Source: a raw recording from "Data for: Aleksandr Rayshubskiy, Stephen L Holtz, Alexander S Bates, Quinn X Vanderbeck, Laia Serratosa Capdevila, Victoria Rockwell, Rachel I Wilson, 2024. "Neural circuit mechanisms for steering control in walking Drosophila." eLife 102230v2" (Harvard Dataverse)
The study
The deposit holds 177 two-photon volumetric trials of the central complex in living Drosophila, from four experimental and four control flies. File names suggest pump puffs (presumably ATP) meant to activate P-EN1 neurons through the channel P2X2 while E-PG compass neurons are imaged; this is inferred.

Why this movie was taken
It is one of the control trials, inferred to carry P2X2 without the P-EN1 driver. No puff is logged, so puff times are unknown. The fly is inferred to be tethered on a ball; walking is not shown. Top: green is channel 1, inferred GCaMP6f in E-PG neurons (60D05); magenta is the red detector, source unknown. Bottom: green dF/F of the same field, black-red-yellow-white for 0 to 2.1, relative to each pixel's 20th percentile. 250 frames, 0.2421 s each, 0 to 60.5 s. Each frame averages 3 volumes of 16 planes (nominal step 6 µm), so depths overlap. Smoothed, enlarged 1.5x, no motion correction: brain movement can alter dF/F, and faint mottling may be noise. The neuropil is not named and may extend out of the field; scale and orientation are unknown.

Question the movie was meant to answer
Without a logged puff, where is the green calcium signal raised, and does its position, extent or strength change over the minute?

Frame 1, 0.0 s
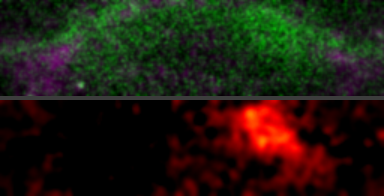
The E-PG neurons, the fly's compass cells, are holding one local patch of raised calcium on one flank of an arch-shaped neuropil. There GCaMP6f (inferred) stands roughly onefold above each pixel's low baseline, with a weaker skirt toward the midline and down the outer slope. The opposite flank carries visible baseline fluorescence but almost no dF/F, so E-PG processes are probably present there but quiet.

In other work, E-PG neurons tile the ellipsoid body and project to the protocerebral bridge. Local recurrent excitation and broad inhibition, the latter partly through Δ7 neurons, confine their activity to a "bump" that encodes heading. When the fly turns, P-EN neurons carry rotation signals and feed E-PG cells with an angular offset, moving the bump. Visual input through ring neurons anchors it.

The patch is what such a bump should look like, although the neuropil is unnamed. A complete bridge would normally show a matching peak in each half, so the single patch may favour the ellipsoid body or a partial view.

In experimental flies, ATP would drive P-EN1 cells through P2X2 and push the bump. This control presumably lacks that driver, so the movie should show how the compass moves by itself, or with unseen turning.

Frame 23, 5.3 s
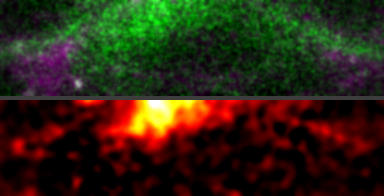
The E-PG population loses its visible bump and then regains a stronger one at a different compass position. By 1.0 s the active patch has spread along the arch toward the crown. By 1.7 s it has faded, and through 4.4 s only faint mottling remains. At 5.3 s calcium surges beside the crown, on the side that was quiet at the start, with dF/F near the top of the scale. E-PG processes there were therefore present but silent, as suspected.

Because both the 1.0 s and 5.3 s patches meet the field's edge, the bump probably slid into unimaged E-PG processes and returned, as P-EN input would do during a turn. Alternatively, activity fell below detection and re-formed; in other work, E-PG activity strengthens with movement. GCaMP6f decays fast enough for either. Slight brain movement may add the weak signal along the outer slopes, but hardly this broad surge. A puff cannot be identified.

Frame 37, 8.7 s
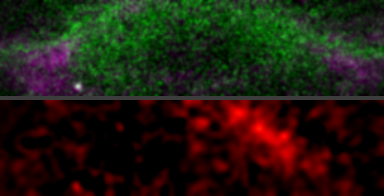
The E-PG bump peaks, slides down its flank, collapses, and then a weaker one appears on the opposite flank. Calcium saturates the dF/F scale beside the crown at 5.8 s. By 6.6 s the active processes reach farther down that slope, and their signal is lower. It fades unevenly, with the stronger part back toward the crown at 7.5 s, and only mottling is left at 8.3 s. At 8.7 s E-PG processes on the flank active at the start show moderate dF/F.

The early slide fits a small heading update through P-EN input. The later switch shows no continuous path across the crown, so the bump either crossed quickly through unimaged processes or lost its recurrent support and re-formed elsewhere; these frames cannot decide.

Thin bands along both outer slopes brighten with the surge and outlast a slight brain shift that ends by about 7 s, while tissue structures in the red detector keep their brightness. E-PG calcium therefore explains the bands better than depth movement. They are probably E-PG axons leaving the neuropil: in other work these cells project to the paired galls as well as the bridge (PMC5440168), so one bump could light both sides.

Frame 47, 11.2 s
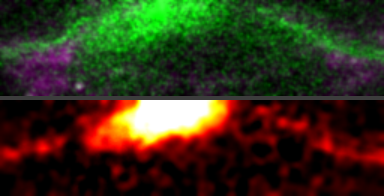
The E-PG bump weakens on its flank, draws back toward the crown, then surges just across it. The flank processes stay moderately active until 9.5 s, and by 10.4 s only a faint, broad signal remains. At 10.7 s calcium picks up at the crown, and by 11.2 s dF/F saturates from there down the opposite slope. Unlike the earlier switch, this one leaves a plausible path across the crown, as expected if P-EN input moved the bump during an unseen turn.

The jump in strength within half a second suggests that recurrent excitation re-engaged, perhaps as the fly began moving. The abandoned flank goes quiet as the new bump peaks, which fits broad inhibition leaving one winner.

The thin outer-slope bands brighten with this surge too, again on both sides, while tissue structures in the red detector barely change. That fits E-PG axons carrying the bump's calcium, and leaves depth movement little part in so local a surge. A puff remains unidentifiable.

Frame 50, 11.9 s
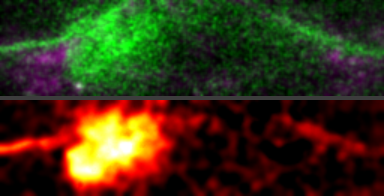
The E-PG bump slides from the crown down the flank that was silent at the start, then holds there. At 11.4 s calcium spans both the fading crown and newly recruited processes lower down. By 11.7 s the crown is nearly back to baseline and the lower flank has strong dF/F, and at 11.9 s the patch has scarcely moved. This unbroken path is the clearest evidence so far for a sliding bump rather than one that dies and re-forms. P-EN input during an unseen turn is the likely driver, with GCaMP6f decay probably adding to the elongated intermediate patch.

The peak is lower than at 11.2 s but stays strong, so recurrent excitation apparently survives the move, unlike the collapse after 6.6 s. The opposite flank shows only mottling, consistent with broad inhibition.

The thin outer band beside the active flank strengthens, while its counterpart stays weaker. If both are E-PG axon tracts, the cells now active probably feed them unequally; the tissue itself shows no movement that would explain the asymmetry.

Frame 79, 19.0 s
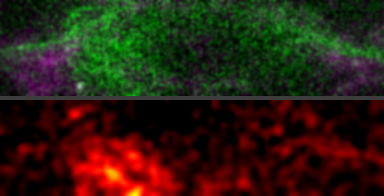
The E-PG bump stays parked on one flank for about six seconds, so the heading estimate is probably nearly constant while its strength varies. GCaMP6f dF/F falls from near saturation to roughly half the scale by 13.1 s, partly recovers at 15.6 s, dips at 16.5 s and rises again at 17.7 s, all in much the same processes. The opposite flank stays at mottling level, so a single winner survives even when weak.

Position and amplitude therefore vary separately here. Recurrent excitation probably keeps the place, while movement or arousal sets the gain; in other work, E-PG bump amplitude rises with turning speed (PMC5440168). Tissue structures in the red detector stay steady, so depth movement explains little of the flicker.

From 18.2 to 19.0 s the active patch slides down the flank and slightly toward the midline until it meets the lower field edge, and the upper flank falls near baseline. A thin arc of E-PG processes over the flank's outer shoulder stays lit while the outer axon band fades, so a different set of neurites is now carrying the signal. A P-EN-driven update toward a part of the neuropil outside the field would fit. No puff can be identified.

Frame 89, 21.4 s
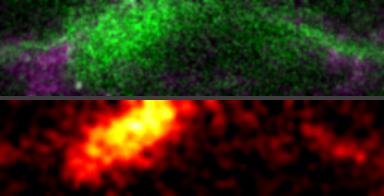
The E-PG bump idles at the lowest visible part of its flank for nearly two seconds, then flares strongly higher up, toward the crown. From 19.0 to 20.9 s the active processes stay against the lower field edge; their dF/F weakens to about 20.2 s, then recovers slightly, with no steady drift. By 21.4 s, within half a second, GCaMP6f nears saturation along the upper flank to the upper field edge, while the lower processes nearest the midline return to baseline.

Because old territory quiets as new territory lights up, gain alone cannot explain the change. A P-EN-driven update during an unseen turn, with recurrent excitation re-engaging, fits best. The thin arc over the outer shoulder stays faintly lit through the idle and recedes as the flare begins, so the two positions involve different neurites. Tissue structures in the red detector look the same before and after, which makes a change of focal depth a poor explanation for either position. The E-PG band opposite brightens with the flare, as an axon tract should. The opposite flank stays otherwise mostly quiet, consistent with a single winner.

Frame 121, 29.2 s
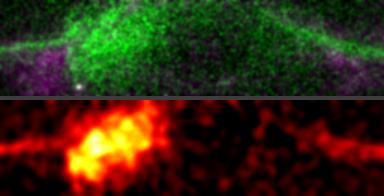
The E-PG bump slides from near the crown back down its flank, nearly disappears, then rebuilds in largely the same processes. GCaMP6f dF/F is strongest at the upper field edge at 22.6 s; by 24.1 s the peak sits lower and the upper processes have quieted. The outer band beside the active flank stays bright across this shift, as expected if E-PG axons keep firing while the bump changes place. A P-EN-driven update during an unseen turn is plausible.

Calcium then flickers between moderate and strong until about 26.0 s, and within half a second only a diffuse residue is left. It partly recovers low on the flank by 27.9 s and approaches saturation by 29.2 s, again reaching somewhat toward the crown. The opposite flank never takes over. Weak recurrent activity, or ring-neuron input if there is a visual scene, probably preserved the heading estimate while gain fell and rose with movement or arousal. The outer bands dim and recover with the bump while the surrounding tissue stays steady, so the dip reflects E-PG calcium far more than depth.

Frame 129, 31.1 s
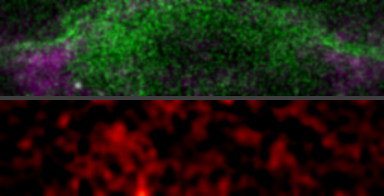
The E-PG bump runs down almost in place, falling from near saturation to mottling in under two seconds with no successor in view. GCaMP6f dF/F near the crown weakens first, by 29.4 s. The lower flank processes hold moderate calcium through 30.1 s, then fade to a patchy remnant at 30.4 s and almost nothing by 30.9 s. The decline is graded and probably slower than indicator decay alone, so E-PG firing likely tapered off as recurrent excitation lost drive, perhaps as the fly slowed or stopped.

The outer E-PG bands outlast most of the flank signal, then dim by 31.1 s, as axons of the same cells would when firing ends. Tissue structures in the red detector stay steady, so focal-depth change does not account for the fall.

The opposite flank stays at mottling level, so no visible rival displaced the bump. A small spot at the lower field edge at 31.1 s leaves open a slide into unimaged processes, but it could be noise.

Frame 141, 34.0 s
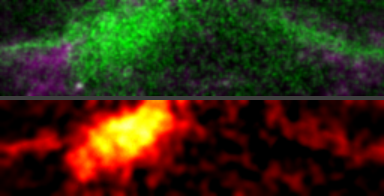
The E-PG bump re-forms on the flank where it ran down, then jumps toward the crown with much higher gain. Weak calcium gathers low on the flank by 31.6 s and grows to a moderate patch by 32.6 s, which stays roughly steady through 33.5 s. Recovery in much the same processes suggests the heading estimate outlived the dim spell, through residual recurrent activity or ring-neuron input. Because the growing patch touches the lower field edge, a return from unimaged processes remains possible.

By 34.0 s, GCaMP6f dF/F nears saturation from mid-flank to the upper field edge, while the lowest processes nearest the midline fall quiet. This resembles the low-idle, high-flare sequence of 21.4 s, although the resting patch sits higher on the flank here and the displacement is shorter. A P-EN-driven update during an unseen turn, with recurrent excitation strengthening, probably fits; neither the landmark spot nor the surrounding tissue suggests a change of depth. The opposite flank stays largely quiet, and no puff is identifiable.

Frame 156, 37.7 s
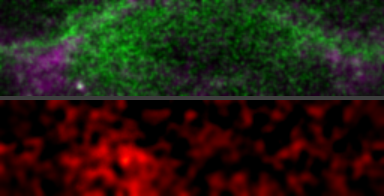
The E-PG bump makes a short excursion toward the crown, returns down its flank, then loses gain until little is left. At 34.5 s GCaMP6f dF/F is concentrated at the upper field edge; by 35.2 s it has spread back downslope at near-saturating strength, and by 36.0 s the upper processes have quieted while the lower flank stays strong. A P-EN-driven turn and return is a plausible cause. Calcium then falls roughly in place to a patchy moderate level at 36.9 s and a faint low remnant at 37.7 s, as if recurrent drive tapered off.

The outer E-PG band on the active side persists until 36.9 s and dims with the last of the bump at 37.7 s, as an axon tract would. The brain shifts slightly around 36.3 to 36.9 s but is back by 37.7 s, when the bump is weakest, so movement explains little of the decline.

This high-flare, slide-down, fade sequence resembles that of 21.4 to 26.5 s. The fly may be repeating similar turns, or the weakening bump may settle toward a favoured location in an uneven network; without walking data, both are guesses. The opposite flank gains no sustained bump.

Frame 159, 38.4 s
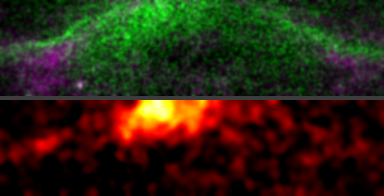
The E-PG bump climbs from its low remnant toward the crown and regains near-saturating strength in about 0.7 s. GCaMP6f dF/F is still weak at 37.9 s, perhaps already a little upslope. At 38.1 s moderate calcium joins the flank to the upper field edge, and by 38.4 s the peak is near saturation there, with a shoulder reaching the crown, while the lower flank has gone quiet.

This is the third low-idle, high-flare sequence, after 21.4 and 34.0 s, and here the intermediate patch gives it a visible path. A P-EN-driven update during an unseen turn, with recurrent excitation re-engaging, is the likely cause. Its recurrence suggests that gain and displacement are coupled, as if turning bouts both wake and move the bump; in other work, E-PG bump amplitude does rise with turning speed (PMC5440168).

The outer E-PG bands brighten with the flare while the surrounding tissue stays steady, so depth movement is unlikely to exaggerate the jump much. The opposite flank stays at mottling level apart from its band.

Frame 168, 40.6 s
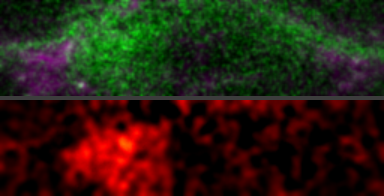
The E-PG bump cannot hold its flare near the crown. It spreads down the flank at lower gain, nearly fails, and then regroups lower down. By 38.9 s peak GCaMP6f dF/F has fallen to roughly half the scale, and by 39.1 s active processes form a long band from the upper field edge to the outer lower flank. A P-EN-driven return would recruit lower cells while calcium from the crown is still decaying, which could explain this dilute, elongated patch.

The patch then weakens, leaving a faint residue near the crown at 39.8 s and a weak mid-flank signal at 40.3 s. By 40.6 s moderate calcium fills the lower flank while the crown is quiet. The outer bands dim from 39.8 s, as E-PG axons should when the bump nearly fails, and the tissue around them does not visibly move. The back-and-forth is therefore probably neural: either the weakened bump wavers in position, or it lapses and re-forms. Recovery on the same flank again suggests that recurrent activity or ring-neuron input preserves a favoured position. The opposite flank gains no sustained bump.

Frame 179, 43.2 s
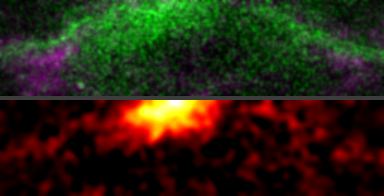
The E-PG bump idles on its lower flank for over a second, weakens, then flares and moves toward the crown. GCaMP6f dF/F stays moderate in much the same processes from 40.6 to 41.8 s and shrinks to a small remnant at 42.3 s. At 42.5 s a moderate band joins mid-flank to the upper field edge, and by 42.8 s calcium saturates at that edge, with a tail down the flank. By 43.2 s the active patch reaches the crown, its peak slightly lower, and the flank below is near baseline.

This is the fourth low-idle, high-flare sequence, and like the third it leaves a visible path. The stepwise advance suggests continued displacement, as P-EN input would produce during an unseen turn, with the tail partly reflecting calcium still decaying. The dip beforehand suggests that the flare needs renewed drive to the recurrent network rather than a steady build-up.

The outer E-PG band on the active side brightens with the flare and fades again at 43.2 s. The landmark spot dims in that one frame, but the rest of the tissue is unchanged, so depth movement probably contributes little. The opposite lower flank stays quiet.

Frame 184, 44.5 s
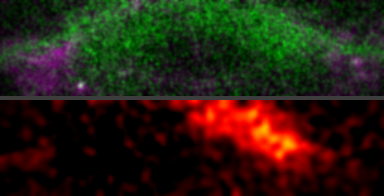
The E-PG bump crosses the crown and moves onto the flank that was active at the start, its first occupation there since about 10 s. After the flare, GCaMP6f dF/F falls to a modest patch near the crown at 43.7 s. By 44.0 s it rebounds at the crown while weaker calcium appears down the opposite slope. By 44.5 s the strongest activity is on that slope, the crown is declining and the old flank is quiet.

This roughly one-second path runs opposite to the crossing at 11.2 to 11.9 s, as P-EN input from the other turning direction might produce. The long patch at 44.2 s probably combines newly recruited cells with decaying calcium, though a new bump growing as the old one faded could also contribute. The landmark spot stays clear from 43.5 s, so depth movement hardly explains the switch.

Unlike earlier flares, this one does not fall back down its original flank, which weakens my guess at 37.7 s of a favoured resting location.

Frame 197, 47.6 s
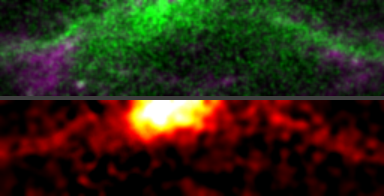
The E-PG bump fails to hold its new flank: it peaks there briefly, draws back toward the crown, runs down almost to nothing, then flares and starts onto the old flank. GCaMP6f dF/F climbs to about two-thirds of the scale on the mid-slope at 44.7 s and is moderate by 44.9 s. By 45.4 s the stronger part is nearer the crown, and by 46.7 s only mottling and weak patches remain. Tissue structures stay clear, so depth movement hardly explains this decline; recurrent drive probably tapered off.

At 47.1 s calcium rises across the crown, and by 47.6 s it saturates slightly toward the old flank. The rebuilt bump thus appears near where the fading one was retreating, as if a weak heading estimate survived, and is then displaced, probably by P-EN input during an unseen turn. Entry from unimaged processes above remains possible. Both outer bands brighten with the flare, as E-PG axon tracts would.

The return softens my argument at 44.5 s against a favoured location, without establishing one.

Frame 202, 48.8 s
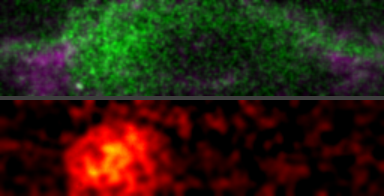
The E-PG bump completes its return to the old flank, but nearly fails on the way: it stretches downslope, fades, then regroups lower down. By 48.1 s, GCaMP6f dF/F has dropped below saturation and forms a band from near the crown to the outer lower flank. P-EN input during an unseen turn could recruit those lower cells while calcium near the crown decays. Both ends weaken by 48.4 s, leaving a faint, patchy flank signal at 48.6 s. By 48.8 s the lower flank again holds a broad, moderate patch and the crown is quiet.

This closely repeats 38.4 to 40.6 s, strengthening the idea of a favored location, whether set by the network, ring-neuron input or repeated behavior. The outer E-PG bands fade as the bump weakens, while the surrounding tissue stays steady, so the stretch, dip and rebound probably all reflect neural activity. The opposite flank remains quiet.

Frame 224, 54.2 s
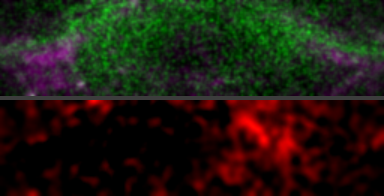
The E-PG bump runs down, rebounds on its lower flank, makes an excursion toward the crown, slides back to the bottom of the field, and is then replaced by modest activity on the opposite flank. GCaMP6f dF/F fades to near mottling by 50.5 s, but the lower flank recovers to about half the scale at 51.0 s. A faint patch lies higher up at 51.5 s, and activity at the upper field edge stays below saturation through 52.5 s, trailing down the flank. This weaker low-to-high excursion suggests that drive to the recurrent network varies in strength rather than switching fully on or off.

From 52.5 to 53.5 s the patch moves steadily downslope until it meets the lower field edge, with the thin arc over the outer shoulder faintly lit, as at 19.0 s. At 53.7 s no bump is visible, and by 54.2 s a weak, broad patch occupies the other flank while the old one is unusually quiet, as expected if broad inhibition leaves one winner. No path crosses the crown, so the bump may have travelled through unimaged processes below the field; re-formation elsewhere remains possible. The landmark spot shifts slightly, but too little to produce this change of side.

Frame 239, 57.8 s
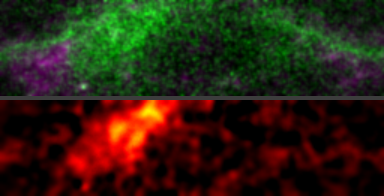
The E-PG bump holds the opposite flank for nearly two seconds, strengthens, then travels back over the crown and flares on the old flank. GCaMP6f dF/F stays on the mid-slope from 54.2 to 55.9 s, growing to about half the scale. This persistence suggests that the switch at 54.2 s was real, and that brain movement accounted for little of it.

By 56.6 s active processes form a band from that slope to a peak at the crown, probably combining newly recruited cells with decaying calcium. At 57.3 s only a dilute patch lies along the old flank; by 57.8 s calcium is strong there, brightest toward the crown, and the abandoned flank is near baseline. P-EN input during an unseen turn is a likely driver, with the weak stage reflecting either lost gain or a fast slide that left little time for calcium to build. The later surge suggests that recurrent excitation re-engaged.

The landmark spot stays clear from 55.4 s, so depth movement hardly explains the crossing.

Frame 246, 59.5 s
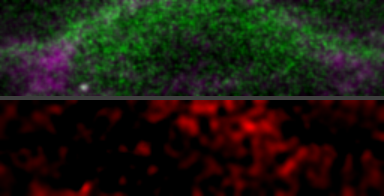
The E-PG bump loses gain on the old flank, and weak activity then reappears across the crown on the opposite slope. GCaMP6f dF/F falls from its flare to roughly a third of the scale by 58.1 s, as the part nearest the crown quiets, then changes little until 58.3 s. That brief hold suggests some E-PG firing continued before recurrent drive failed. By 58.8 s only diffuse mottling remains.

Faint calcium gathers at the crown at 59.0 s and spreads down the opposite slope by 59.3 to 59.5 s, while the old flank drops to near baseline. This looks like a fourth return to the starting flank, after 8.7, 44.5 and 54.2 s, probably driven by P-EN input during an unseen turn, though at such low gain the network could also have re-formed its bump there. The signal barely exceeds mottling, but its persistence on one side favours a real, weak bump.

The landmark spot stays clear, so depth movement hardly explains the collapse. With no identifiable puff, the compass has changed in both position and strength throughout the minute.

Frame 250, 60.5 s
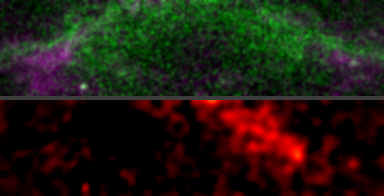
The E-PG network turns the faint activity on the starting flank into a definite bump, confirming that the return suspected at 59.5 s was real. GCaMP6f dF/F gathers on the upper to middle slope by 59.8 s and peaks at about half the scale at 60.0 s, then weakens and persists as a band from the crown to mid-slope through 60.5 s. The brightest end is slightly farther downslope by then, a hint of drift no larger than the patchiness.

Growth in place, after weak activity had spread over the crown, suggests that recurrent excitation amplified a heading signal already there, while broad inhibition probably keeps the old flank silent. The landmark spot stays clear, so depth movement hardly explains the rise. A small outer spot at 60.5 s is probably slight brain movement rather than a second bump.

The minute ends near where it began. With no identifiable puff, unseen turning and changing arousal remain the likeliest, though untested, causes of the bump's travels and fluctuating strength.

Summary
E-PG neurons, the fly's compass cells, carry heading as a local bump of activity. In other work, recurrent excitation sustains it, broad inhibition keeps one winner, and P-EN input moves and helps maintain it (PMC5440168). Here GCaMP6f (inferred) showed mostly one bump, travelling over an arch-shaped neuropil, probably the ellipsoid body.

It began on one flank (0.0 s), faded by 1.7 s, then surged beside the crown on the other side (5.3 s). It reappeared on the starting flank (8.7 s), then crossed the crown and slid down the opposite flank (10.7 to 11.9 s). It stayed on that side until about 43 s, sinking once to the lower field edge (19 to 21 s) and repeatedly dimming low on the slope and flaring toward the crown (21.4, 34.0, 38.4, 42.8 s). It then alternated: starting flank (44.5 s), opposite (47.6 s), starting (54.2 s), opposite (57.8 s), and finally starting flank again (59.5 to 60.5 s).

Unseen turning and changing arousal are probable causes, but the movie cannot test them.

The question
The movie answers the descriptive question clearly, except where the bump leaves the cropped field. Calcium is raised mainly in one patch at a time, on either flank or at the crown. Position changes: starting flank at 0.0 s, lower edge of the opposite flank at 19.0 s, crown at 47.6 s, starting flank at 60.5 s. Strength can change without position, from a faint remnant (37.7 s) to saturation (47.6 s) overall. Extent ranges from compact patches to long bands during some shifts, partly because calcium decays slowly. Tissue structures in the red detector stay steady apart from slight shifts, so brain movement explains few of these changes.

Cause is not answered. No puff time can be recovered, so the movie shows substantial unexplained bump dynamics but cannot establish that ATP had no effect.

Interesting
1. Flares often coincide with displacement toward the crown, from low, dim activity (21.4, 34.0, 38.4, 42.8 s). Turning may both move the bump and raise its gain; bump amplitude rises with turning speed in other work (PMC5440168). Two other control trials of this fly also show stronger signal near the crown than on the lower flank, so differing regional baselines could contribute. Confidence is moderate for the pattern, low for the cause. Test with simultaneous ball tracking and P-EN silencing.

2. The bump often fades almost completely, then returns on the same flank (26.5 to 29.2, 30.9 to 32.6 s). Subthreshold activity or ring-neuron input may preserve heading. It can also leave by the lower field edge: it slid there at 53.5 s, vanished, and activity then appeared on the other flank (54.2 s). Confidence is moderate for recovery, low for memory, since the bump could hide in unimaged processes. Test by imaging the whole neuropil in darkness and with a visual cue, with and without ring-neuron silencing.

3. Thin bands on both outer slopes brighten and dim with the bump (5.8, 11.2, 47.6 s), while tissue structures do not, so they are probably E-PG axons, perhaps bound for the galls. They follow activity on the stronger flank more than on the starting flank. Confidence is moderate for a calcium signal, low for the target. Test with single-cell labelling and separate planes.

